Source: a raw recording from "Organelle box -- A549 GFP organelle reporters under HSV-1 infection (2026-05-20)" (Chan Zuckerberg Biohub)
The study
Live human A549 lung adenocarcinoma cells, each well carrying one GFP-tagged organelle marker, were left uninfected or infected with mCherry-tagged herpes simplex virus 1 (MOI 3) and imaged on a spinning-disk confocal every 3 h.

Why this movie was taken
It is one field of the uninfected control well A2, one of 9 control fields with this marker, for comparison with 16 fields of infected well B2. Nobody chose it for what it shows. Top left: GFP-GOLGA2, a Golgi marker (maximum projection, which may not span the full cell depth). Top right: label-free phase reconstructed from brightfield, one plane. Bottom left: the viral mCherry channel, one plane; no virus was added to this well. Bottom right: Hoechst (DNA), one plane. Eight frames, at 0, 3, 6, 9, 12, 15, 18 and 21 h after virus was added to the infected wells; 0.349 µm per pixel. Fluorescence is reduced in size, at fixed contrast with gamma 0.7, and bright parts can saturate. Bleaching, drift and focus are uncorrected. Cells can move, divide or detach unseen between frames, and fields of one well may overlap.

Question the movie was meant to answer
Without infection, how do the Golgi marker, cell outlines, nuclei and cell number look over 21 h, as a baseline for the infected wells?

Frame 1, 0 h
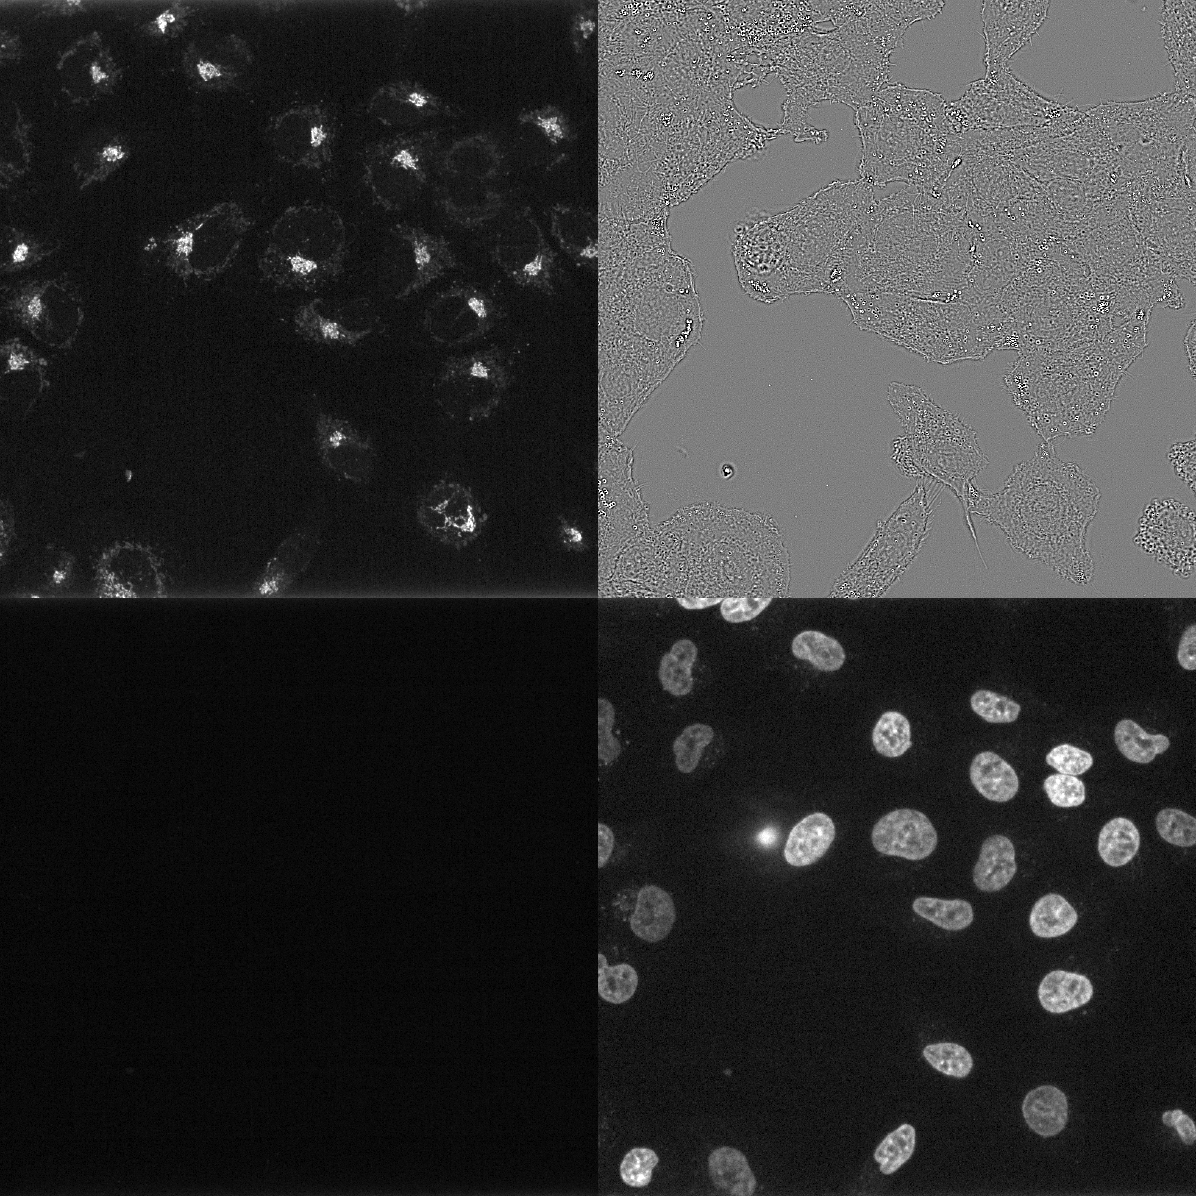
These A549 cells, an epithelial line from lung adenocarcinoma, grow as flat islands with bare substrate over about 30% of the field. GOLGA2 (GM130) is a matrix protein on the cis face of the Golgi, where it helps tether incoming vesicles and link stacks into a ribbon. In interphase, dynein and microtubules normally gather that ribbon near the centrosome; in mitosis it breaks up and then reassembles. HSV-1 is known from other work to fragment the Golgi (PMC7948757), so this uninfected well shows how much its form varies without virus.

At the start the population looks mostly healthy and in interphase. Roughly 30 nuclei, some cut by the field edge, have textured chromatin; most are smooth ovals, but several are already indented or lobed. Most cells hold one compact GOLGA2 cluster beside the nucleus, plus fainter signal around it. The viral channel is essentially dark, as expected.

Variation is already present. One cell low in the field has its Golgi spread in strands over the nucleus, and another at the lower edge has it loosely ringed around the nucleus. Two small, bright, touching nuclei lie within dim GOLGA2 signal and lack a compact ribbon; they may be recent daughters still rebuilding their Golgi, or one binucleate cell with low expression. A blurred Hoechst spot coincides with a granular lump at an island's edge, probably a dying cell or remnant above the focal plane. Open space leaves room for spreading and division.

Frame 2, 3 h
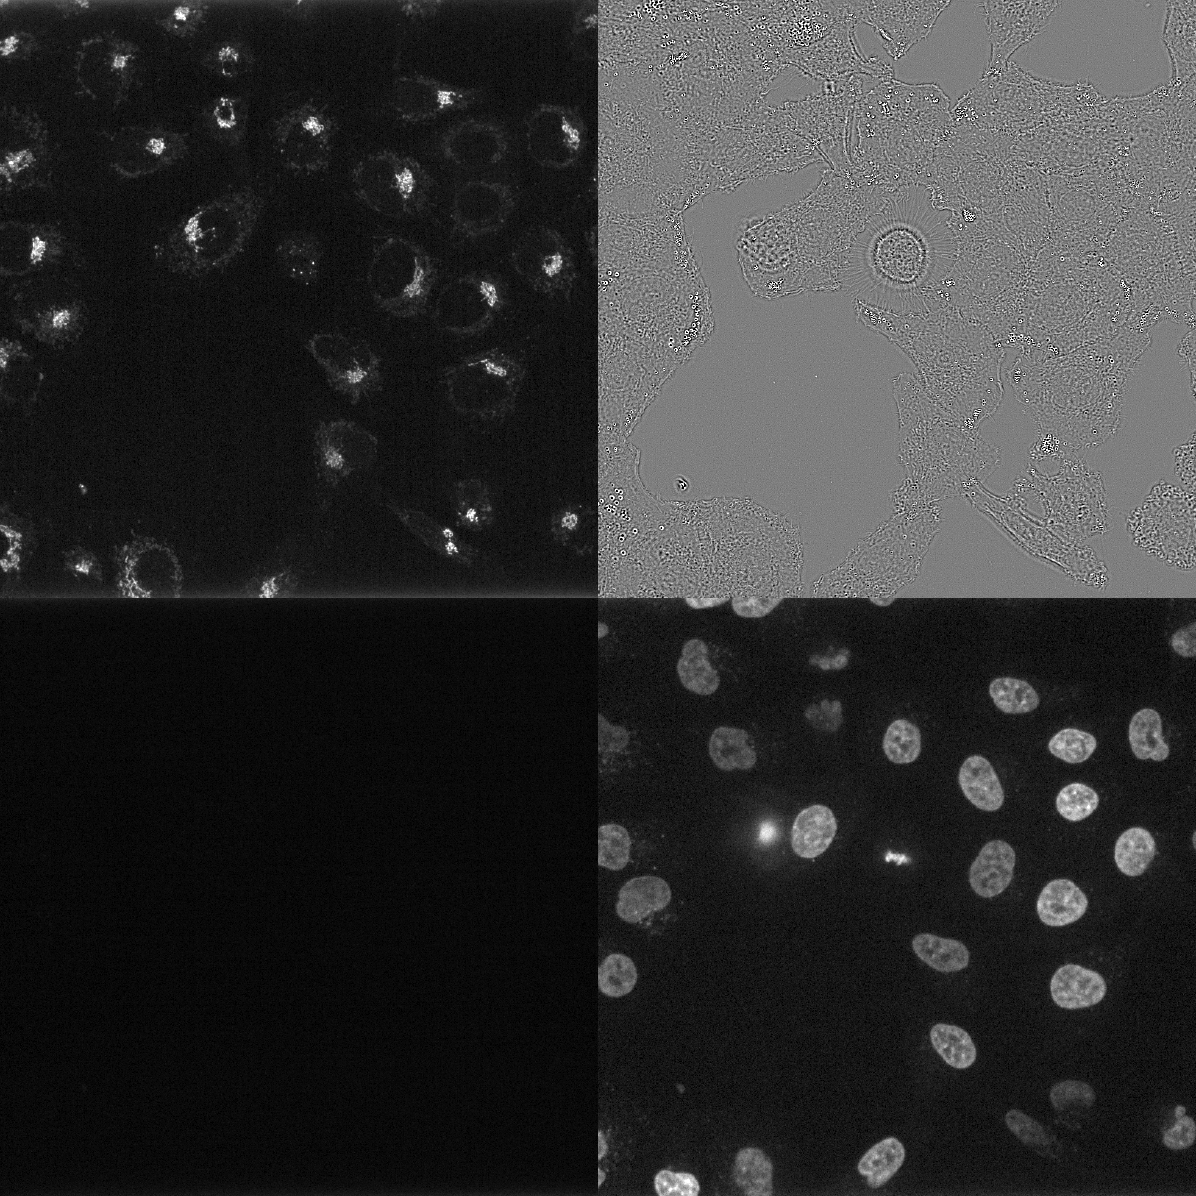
The uninfected cells are cycling, so the Golgi is being taken apart and rebuilt without virus. The large-nucleus cell near the island's centre, which had a compact ribbon at 0 h, is now in mitosis: it has rounded up, its chromosomes form a narrow plate resembling metaphase seen edge-on, and its GOLGA2 signal is dim haze with a few puncta. Mitotic kinases such as CDK1 are known to drive this dispersal (PMC9263219).

Near the top, one nucleus has been replaced by two small, lobed ones, probably daughters in telophase or early G1. Each already has a bright, locally gathered Golgi, though still as a broken ring of pieces with a dark centre, so most reassembly fits within 3 h but the ribbon is not yet compact. The low cell with strand-like Golgi also appears to have divided into two; its strands may have been a ribbon loosening before mitosis. The lower-edge cell keeps its Golgi spread along the nucleus.

The formerly touching nuclei have moved apart, favouring sister cells over one binucleate cell. Both still show only faint perinuclear GOLGA2, so low marker expression now seems likelier than slow rebuilding. The viral channel remains dark.

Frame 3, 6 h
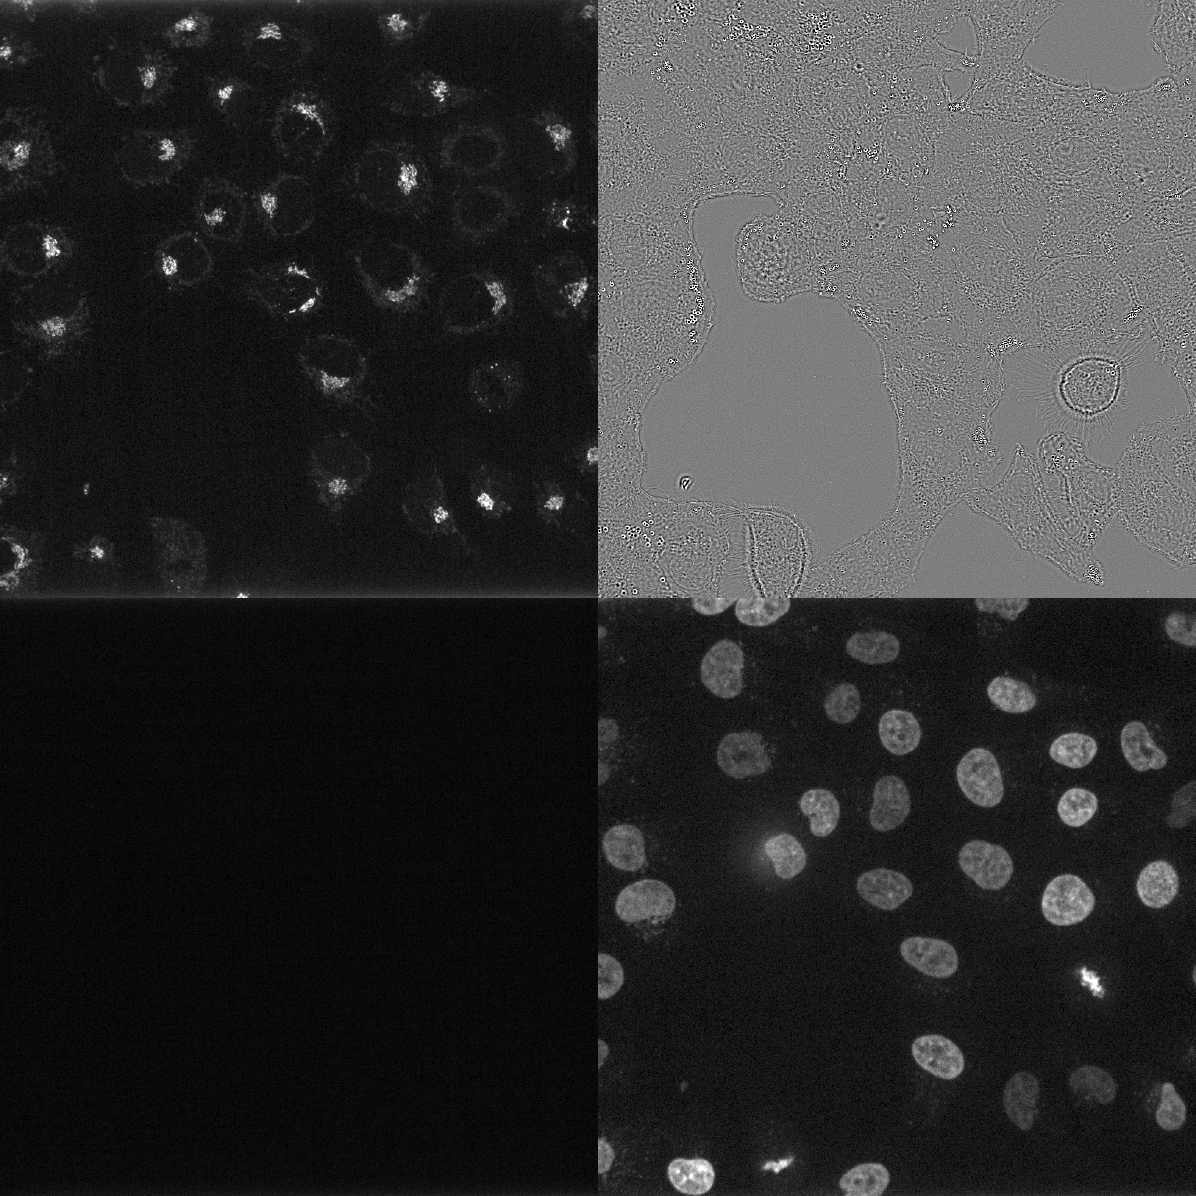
The uninfected cells keep dividing, so Golgi breakdown and recovery remain part of the virus-free baseline. The metaphase cell at the island's centre has become two well-separated interphase nuclei. One daughter has a compact GOLGA2 cluster, while the other's is strung out in bright pieces along the nucleus, perhaps a ribbon not yet fully gathered. The large nucleus to its left was still intact at 3 h but is now two indented nuclei, each with a compact Golgi, so mitosis and reassembly together can fit between frames.

Two more cells have entered mitosis, with chromosomes in plate-like masses and GOLGA2 reduced to haze and scattered puncta. The right one, whose Golgi was a cluster at 3 h, has rounded on thin radial strands that are probably retraction fibres. The lower-edge one is the cell whose Golgi was already spread around its nucleus at 0 and 3 h, so both compact and loosened ribbons can precede mitosis.

At the right edge a cell with a faint, out-of-focus nucleus shows only GOLGA2 puncta and one brighter piece, without condensed chromosomes; it may be stressed or lie above the focal plane.

The lobed daughters near the top now have smooth oval nuclei and compact Golgi, consistent with G1 progression. The faint sisters remain faint, further supporting low expression. The viral channel stays dark.

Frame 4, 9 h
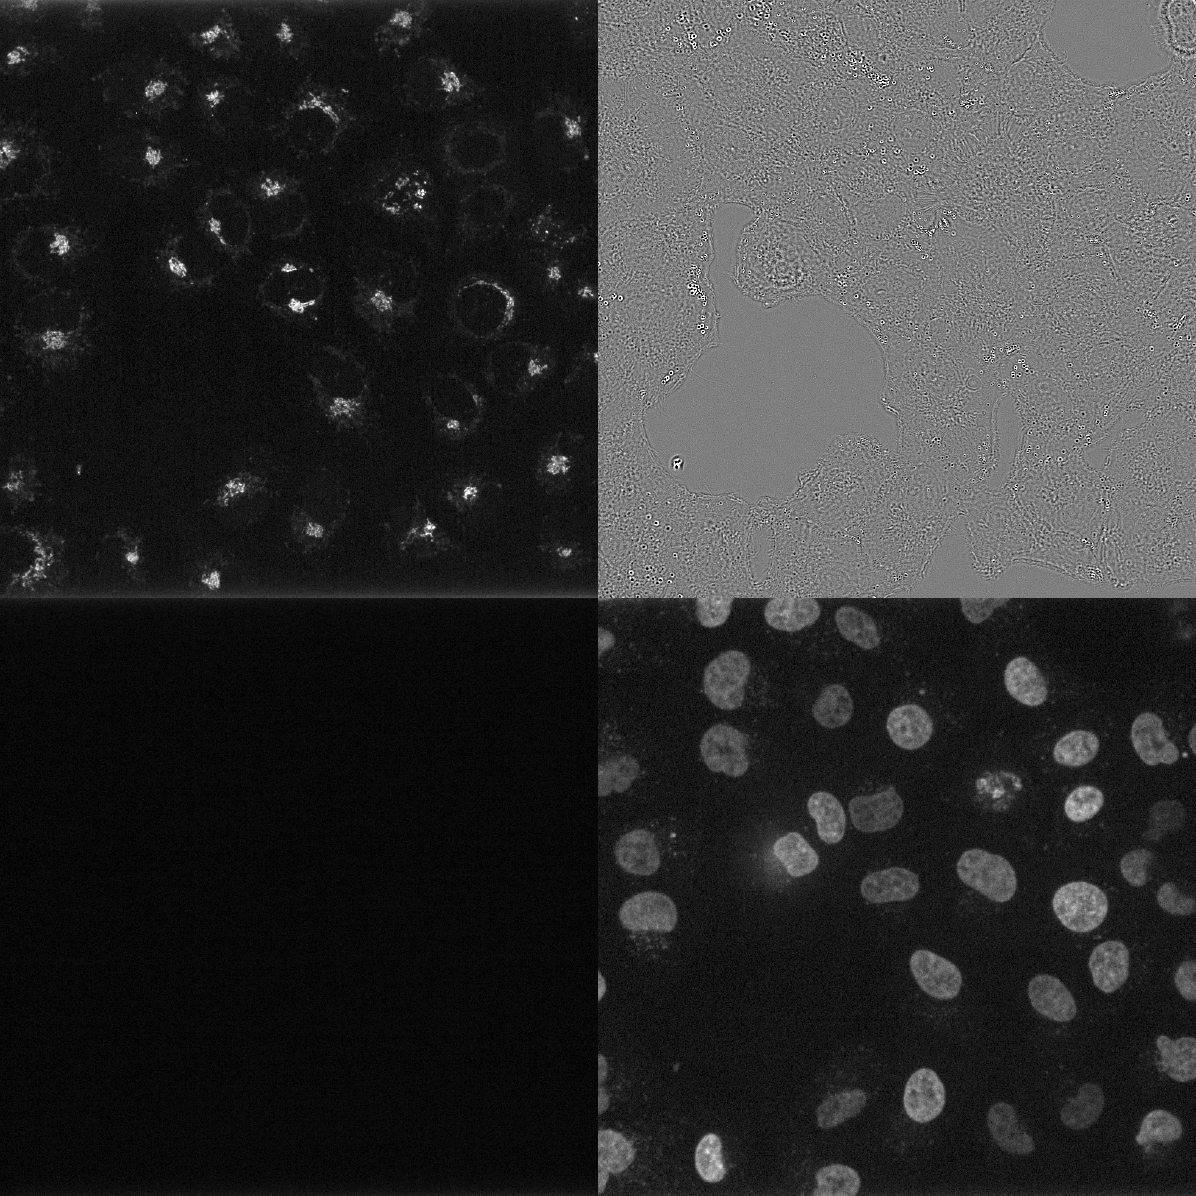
The uninfected cells keep cycling, and their Golgi varies widely in form even outside obvious mitosis. The rounded metaphase cell near the right side has become two separated, flattened daughters that refill its clearing; one has a compact GOLGA2 cluster, the other a spot plus a partial ring. Farther right, another nucleus has been replaced by a smaller pair, each with its own Golgi. The lower-edge plate is also gone; a small, dim nucleus with loosely clumped GOLGA2 now lies in a cell spreading into the bare gap there and is probably one daughter, while its sister cannot be assigned.

A large nucleus above the island's centre has condensed into clumps while its compact Golgi broke into bright blobs, probably prophase or prometaphase; early death remains possible until its outcome is seen. A rounded cell in the upper right corner may also be entering mitosis, its DNA largely out of the focal plane.

The daughter with strung-out Golgi has drawn it into two main pieces, so gathering is under way but takes longer than 3 h. Another large nucleus is now rimmed by GOLGA2 without visible chromatin condensation, and a cell near the top has kept a long arc since 6 h. The cell with scattered puncta still has no ribbon. Cells continue to close the bare gap, now about 12% of the field, and the viral channel stays dark.

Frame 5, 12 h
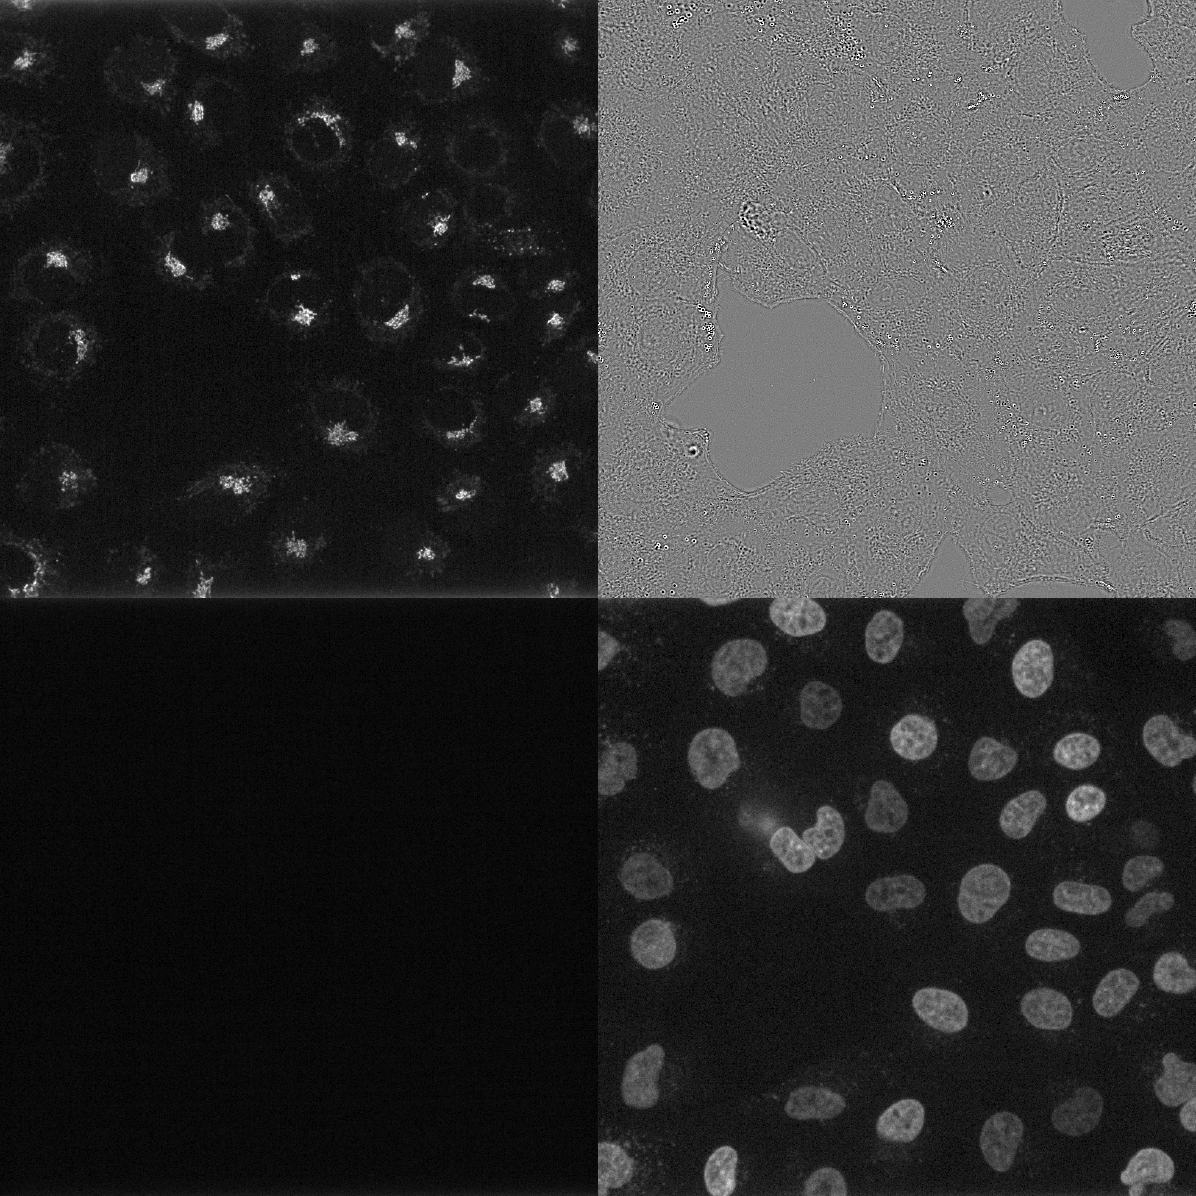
The uninfected cells continue to divide, and this interval settles the prophase-or-death question. The condensed nucleus above the island's centre has become two smooth interphase nuclei, each with a compact GOLGA2 cluster, so its Golgi blobs were mitotic fragmentation that reversed within 3 h. The large nucleus rimmed by GOLGA2 has also been replaced by two smaller ones, suggesting its ring was a ribbon unlinking in late G2, though the division itself went unseen. Their Golgi lies in arcs and separate pieces, perhaps still gathering. The cell near the top still carries a long arc and has not divided, so an arc need not mean that mitosis is imminent.

The daughter with strung-out Golgi now holds most of it in one cluster with a small separate piece, continuing its slow gathering. Farther right, the cell with scattered GOLGA2 puncta has had no ribbon since 6 h; its nucleus is fading and its body is turning granular, so it is probably dying or lifting out of the focal plane.

In the upper right corner, the rounded cell has given way to a flatter cell with an indented nucleus and a clustered Golgi, consistent with mitotic exit, although no sister can be confirmed at the field edge. Spreading cells keep narrowing the gaps, and the viral channel stays dark.

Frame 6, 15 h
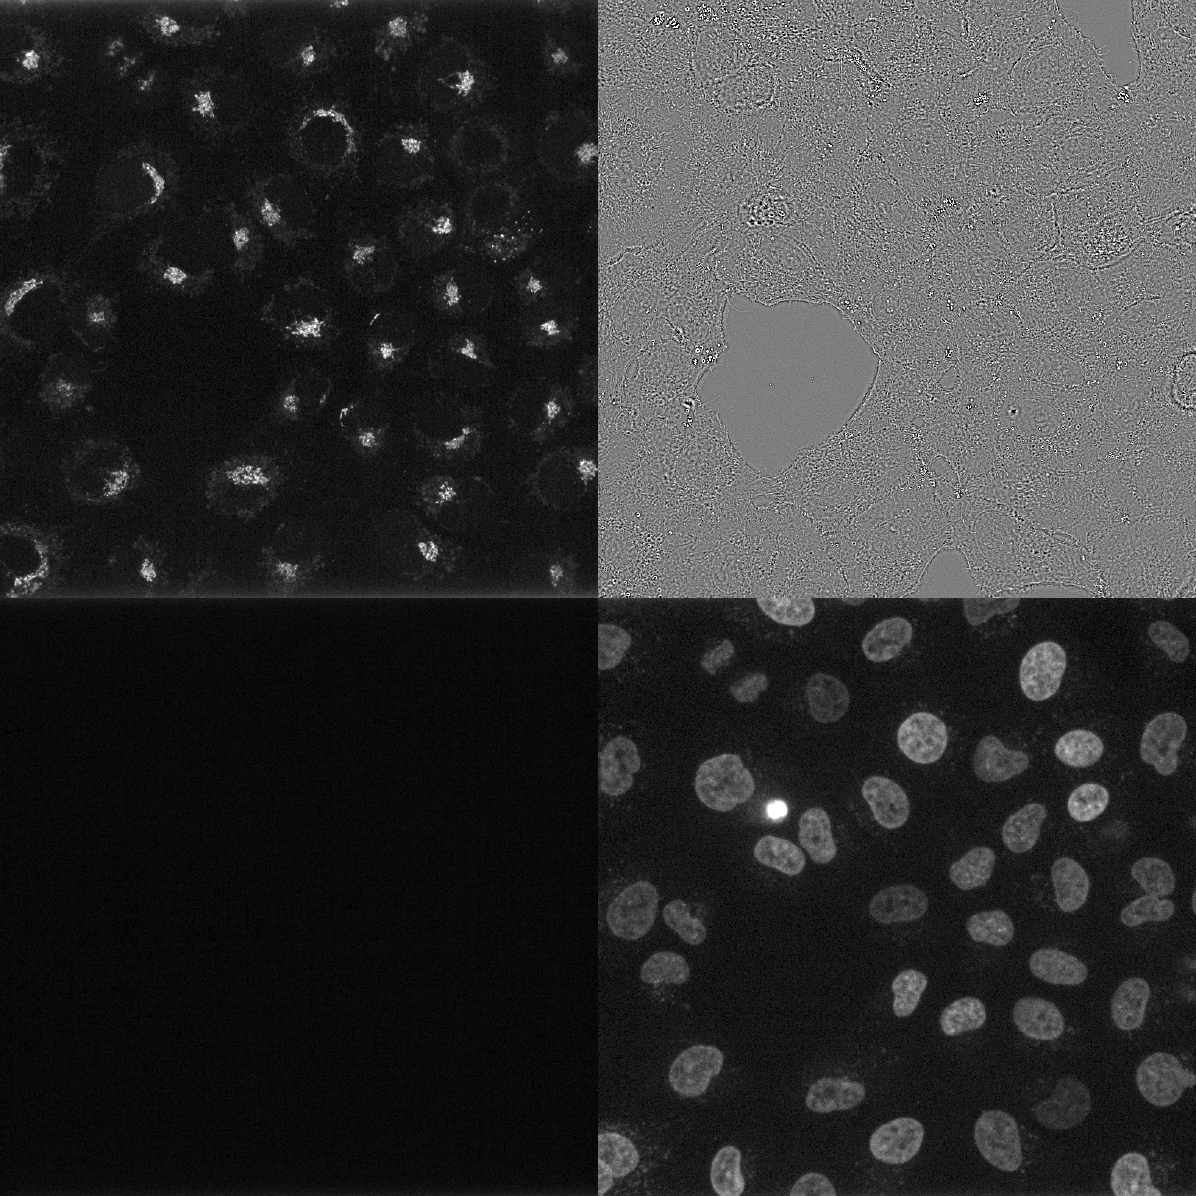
The uninfected cells keep up a brisk division rate, and at least four large nuclei have become pairs in this interval. All four had fairly compact Golgi at 12 h, so a stretched ribbon is not a necessary sign of coming division at this sampling. Three pairs are already smooth or indented interphase nuclei, mostly with a gathered GOLGA2 cluster, though some retain a stray strand or looser pieces. The fourth, near the top left, is still small and lobed, with only dim GOLGA2 pieces beside each nucleus, so it probably left mitosis recently and is rebuilding its Golgi.

The daughters whose Golgi lay in arcs at 12 h now have compact clusters, supporting slow ribbon gathering. Three larger nuclei carry GOLGA2 arcs, which might precede division: one near the top, where the arc has lengthened since 6 h to cover about half the nucleus, one beside the granular lump and one at the left.

At the granular lump, the blurred Hoechst signal is now an intense, compact ball, consistent with pyknotic chromatin in a dying or dead cell. It may have settled into focus rather than newly condensed. The cell with scattered puncta remains scattered, its nucleus fainter and its body coarsely granular. A cell at the right edge has rounded, with its DNA out of the focal plane, perhaps for mitosis. The viral channel stays dark, so this death occurs without detectable virus.

